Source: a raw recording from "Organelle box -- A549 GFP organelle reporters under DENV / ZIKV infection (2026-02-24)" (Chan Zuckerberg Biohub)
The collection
Live A549 human lung adenocarcinoma cells, each well carrying one GFP-tagged organelle marker, were imaged in 3D every 6 h on a spinning-disk confocal in two uninfected wells, one Dengue-virus well and one Zika-virus well, so that organelles can be compared across conditions.

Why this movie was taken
It is one field of an uninfected control well (A4), one of 17 uninfected fields with this marker; nobody chose it for what it shows. Left: GFP-tagged ATG101, a marker for autophagosome formation sites, as a maximum projection that may not span the cells' whole depth (gamma 0.7, fixed contrast, reduced in size; brightest parts can saturate). Right: label-free phase of the same field, one plane. Virtual-stain channels are not shown. 0.352 µm per pixel. Only 4 frames, at 0, 6, 12 and 18 h after the first; no virus was added to this well. Cells can move, divide or detach unseen between frames. Bleaching, drift and focus are not corrected, and fields of one well may overlap.

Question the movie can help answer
How are the ATG101 signal and the cells' number, shape and arrangement in an uninfected field at each time point, and does anything change over 18 h?

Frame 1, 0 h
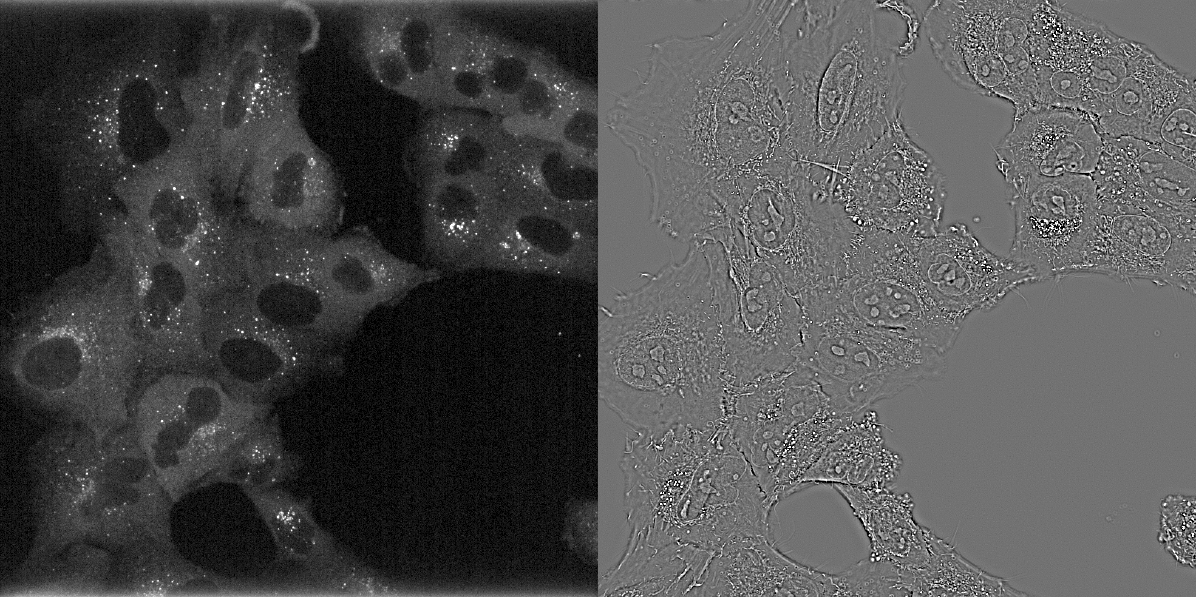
These A549 cells carry GFP on ATG101, a subunit of the ULK1 complex with ULK1, ATG13 and FIP200. From other work, ATG101 pairs with ATG13 and stabilises it. In fed cells mTORC1 restrains the complex, which stays largely cytosolic; when autophagy is induced, it gathers at ER-associated sites and starts phagophore growth. This uninfected well supplies the baseline against which Dengue or Zika effects can be judged, so the question is how much ATG101 clusters without virus.

At 0 h most ATG101 is diffuse in the cytoplasm and the nuclei are dark, so the tagged protein is largely excluded from them. Nearly every cell also has puncta, often concentrated beside the nucleus, with numbers varying widely between neighbours. That fits basal autophagy, but a still image cannot measure flux. Some bright spots may instead be lysosomal GFP or autofluorescence: in one cell of the right-hand island the brightest cluster lies over dense phase granules. A small ring beside another nucleus could be a vesicle, identity unknown.

Roughly two dozen cells form two flat epithelial sheets, linked by a tapered cell and bordered by bare substrate. They are well spread, with clear nucleoli and no obvious rounded mitotic cell, leaving ample room to migrate and divide.

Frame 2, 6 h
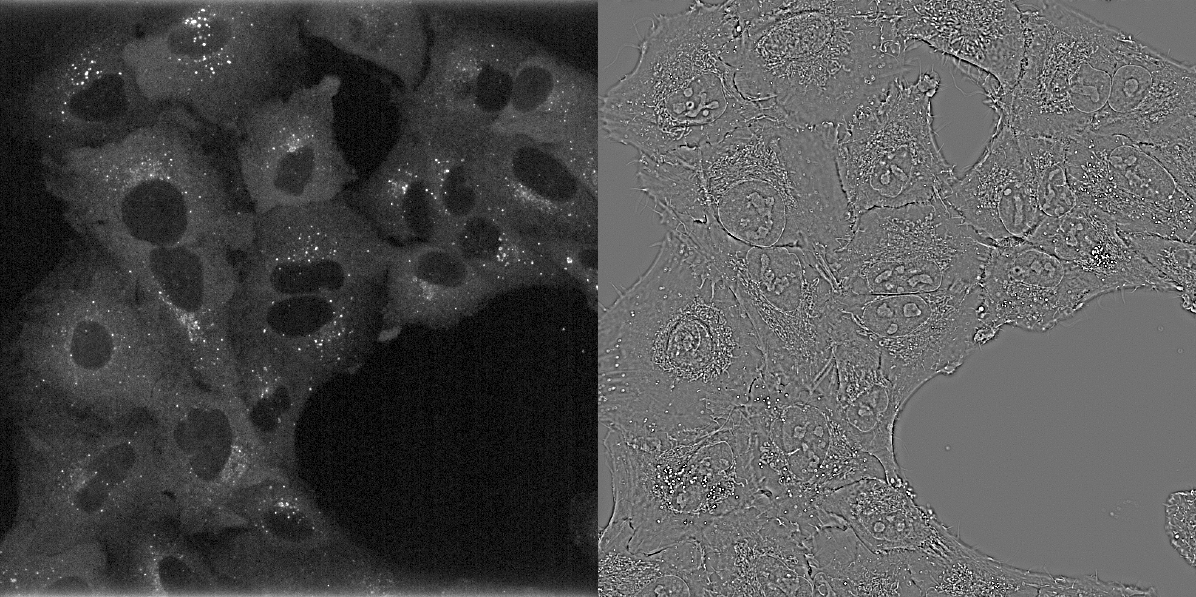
The cells have migrated and spread, turning the two sheets into one nearly continuous epithelium. The broad channel between them has shrunk to a small enclosed gap, and cells now cover the bare hole near the lower edge; bare substrate falls from about a third to under a quarter of the field. Cells bordering open substrate carry broad, ruffled or blunt protrusions, consistent with actin-driven crawling into free space. Nuclear number is still roughly two dozen and no cell is rounded for mitosis, so rearrangement probably explains most of the closure, though divisions or exchange across the field edge could go unseen.

ATG101 keeps its layout: diffuse cytoplasm, dark nuclei and uneven perinuclear puncta. Its distinct spots are about a fifth sparser per area of cell than at 0 h, while the diffuse level holds. Other uninfected and virus-well fields show a similar dip, so a shared cause such as spreading, settling of the cultures or imaging is likelier than an event in this sheet. The brighter central cell, probably the one that held the ring, now shows a compact cluster beside its nucleus and no obvious ring, suggesting local turnover or repositioning of these structures. Dense phase granules coincide with bright signal in a right-hand cell but with only sparse puncta in a lower-left cell, so granules alone do not account for the GFP spots.

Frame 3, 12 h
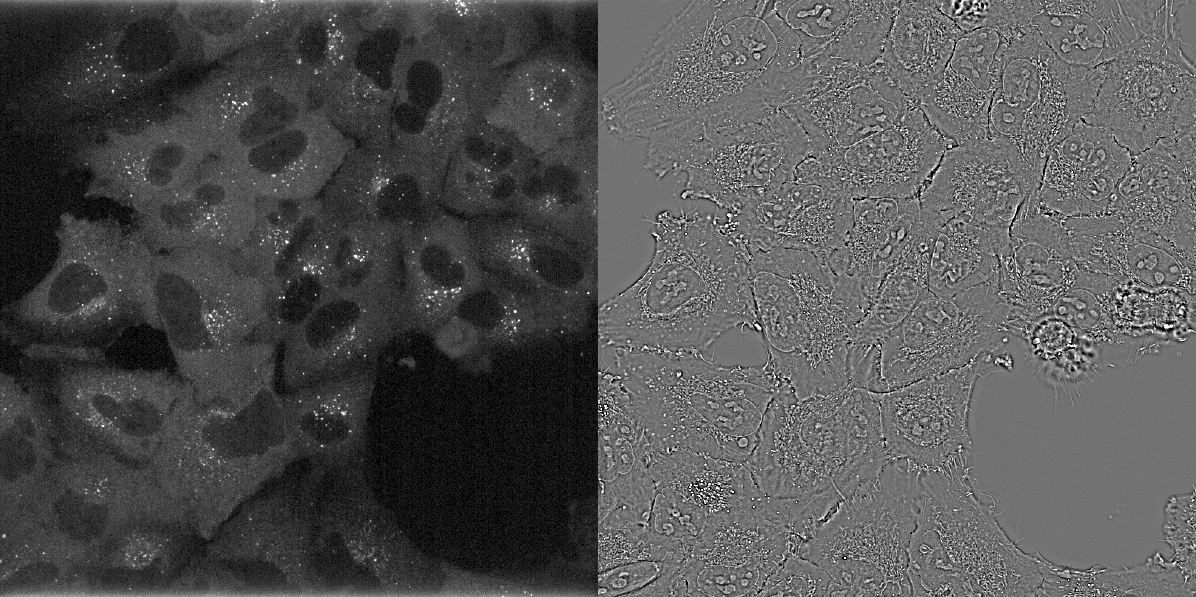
The sheet keeps advancing into free space and is now more crowded. The small enclosed gap near the top has closed, and the margin around the large bare area has moved inward by roughly 15 to 25 µm, nearly halving it. The sheet has also opened elsewhere: the bay of bare ground on the left, present since 0 h, has cut a narrow notch between two cells, and a small hole has appeared nearby where cells were continuous at 6 h, so neighbours are pulling apart as well as closing gaps. Nuclei now number about thirty or more, and several are small and closely paired. Division probably contributes, but none was seen completed and cells may have entered from outside. One cell on the right holds several nuclear profiles within a single outline, so it may be multinucleated or have a lobed nucleus.

Two rough, granular bodies have appeared at the right margin. One is a round cell about 14 µm across with fine radiating fibres and, beside it, what look like blebs; its ATG101 is diffuse, with no puncta and no dark nucleus. Retraction fibres form both in mitotic rounding and when interphase cells detach (PMC10165398), and ATG13 studies report that autophagy is repressed in mitosis (PMC7138195). It could therefore be a dividing cell as well as a detaching or dying one. The second, elongated body is unresolved.

ATG101 otherwise stays diffuse and low in nuclei, with perinuclear puncta in most cells. Spot density per area of cell matches 6 h, so crowding has not visibly shifted this pattern.

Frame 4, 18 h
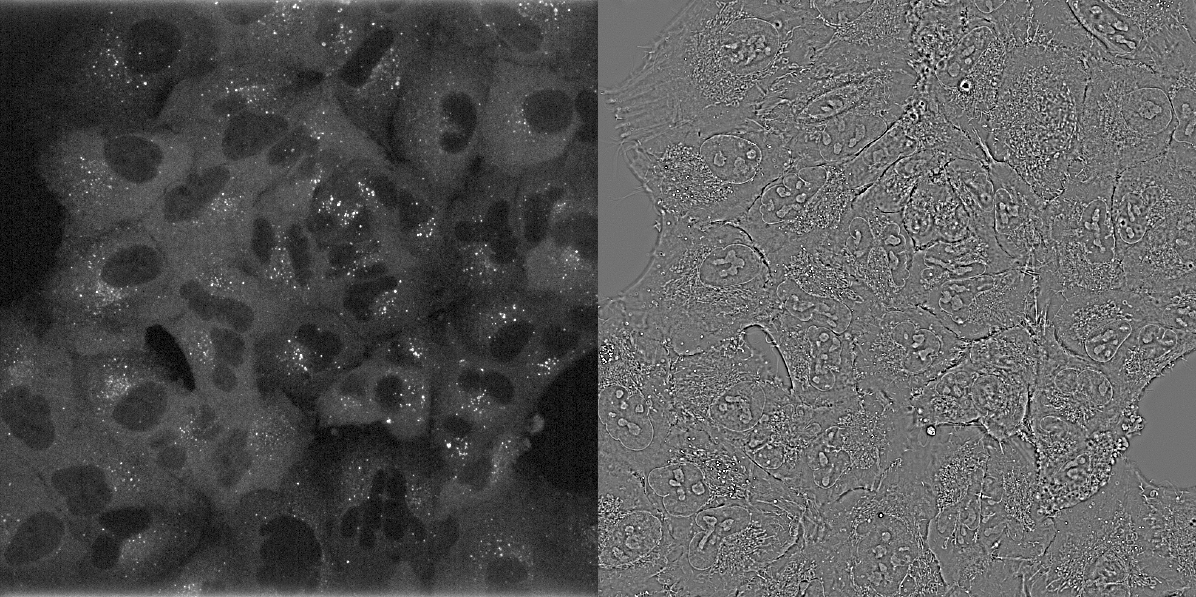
The epithelium has now filled most of the large bare area. Its left margin advanced by roughly 60 µm, more than twice as far as in the previous interval, leaving a smaller bare pocket at the right. Cells also closed the left-hand notch, though the bay it opened from persists, and the nearby hole is now a slit. Migration and spreading probably drive this, helped by more cells: nuclei number about forty, many smaller and tightly packed. Proliferation is likely, but no division was seen completed and entry from outside remains possible.

The two granular bodies are no longer where they were. A rough, granular cell with dim GFP blebs at its edge lines the remaining pocket; it has a visible nucleus and bright puncta, so it may be a respread or stressed cell, perhaps carrying debris from them. One lower cell shows a cluster of nuclear lobes, perhaps a multinucleated or lobulated cell, or overlapping neighbours.

ATG101 remains cytoplasmic, low in nuclei and unevenly punctate beside them, even in cells on newly covered ground. Spot density per area of cell is close to that at 6 and 12 h, so after the early dip the snapshots suggest a steady basal pattern, though they cannot measure autophagic flux.

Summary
From other work, ATG101 stabilises ATG13 within the ULK1 complex (PMC8430637). mTORC1 restrains this complex in fed cells, and autophagy induction gathers it into spots beside the ER where phagophores form (PMC5869855). In these uninfected A549 cells, ATG101 stayed mostly diffuse in the cytoplasm and low in nuclei at all four times, with uneven, often perinuclear puncta that fit basal autophagy.

Around this pattern the epithelium reorganised. At 0 h, roughly two dozen cells formed two linked sheets beside bare substrate, which covered about a third of the field. By 6 h they had joined into one nearly continuous sheet with little change in number. By 12 h, about thirty or more nuclei were present and the margin had advanced 15 to 25 µm, while the bay on the left cut a notch into the sheet, a small hole opened nearby and two granular bodies appeared at the right. By 18 h, the margin had moved about 60 µm further, about forty nuclei filled most of the field, the notch had closed, the hole was a slit and only about 5% was bare. Migration and spreading probably drove closure, with division likely contributing.

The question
The movie answers this partly. All four frames show diffuse cytoplasmic ATG101 with variable puncta and no field-wide rise. Distinct spots per 1000 µm² of cell were about 7 at 0 h and between 5.5 and 6 at 6, 12 and 18 h: a dip of about a fifth, then a plateau. Two other uninfected wells' fields behaved differently later, continuing to fall, while every field checked dipped by 6 h, including one Dengue and one Zika field; the dip may therefore reflect spreading, settling or imaging. Total spots stayed near two hundred as nuclei increased, so spots per nucleus probably fell as cells became smaller. The cells do change: 0 to 6 h shows sheets merging without an obvious increase in number, and 12 and 18 h show more, often smaller and more crowded nuclei and a shrinking bare area. Nuclear counts are approximate, and cells may have entered the field; no division was seen completed, though one rounded cell at 12 h could be mitotic. Spot counts depend on a detection threshold, and brief responses between frames could be missed. Steady puncta do not establish steady autophagic flux, and one field cannot represent all the controls.

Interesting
1. Neighbouring cells differ strongly in ATG101 puncta at every time. This could reflect cell-cycle stage, local nutrient state or reporter level. The variation is clear, its cause unknown. The rounded 12 h cell, with even GFP and no puncta, would fit the reported repression of autophagy in mitosis (PMC7138195) if it is dividing. Track cells every few minutes with a cell-cycle reporter, and count spots that colocalise with FIP200 or WIPI2, with and without a ULK1 or VPS34 inhibitor.

2. Bright GFP clusters sometimes overlie dense phase granules (0 h, right-hand island), but another granular cell has few spots (6 h, lower left). Some signal may be lysosomal GFP or autofluorescence rather than initiation sites. I am moderately confident in the mismatch, much less in its meaning. Image untagged cells, and add LAMP1 and lipid-droplet labels.

3. Lobed or multiple nuclei recur: a lower cell at 0 h with joined lobes, a right-hand cell at 12 h with several nuclear profiles in one outline, and a lower cell at 18 h with many lobes. Similar nuclei appear in another uninfected well. They could be multinucleated or lobulated cells after failed division, or overlapping cells; confidence is fair that they recur, low for the cause. Use DNA and membrane labels in 3D, with frequent imaging to catch their origin.

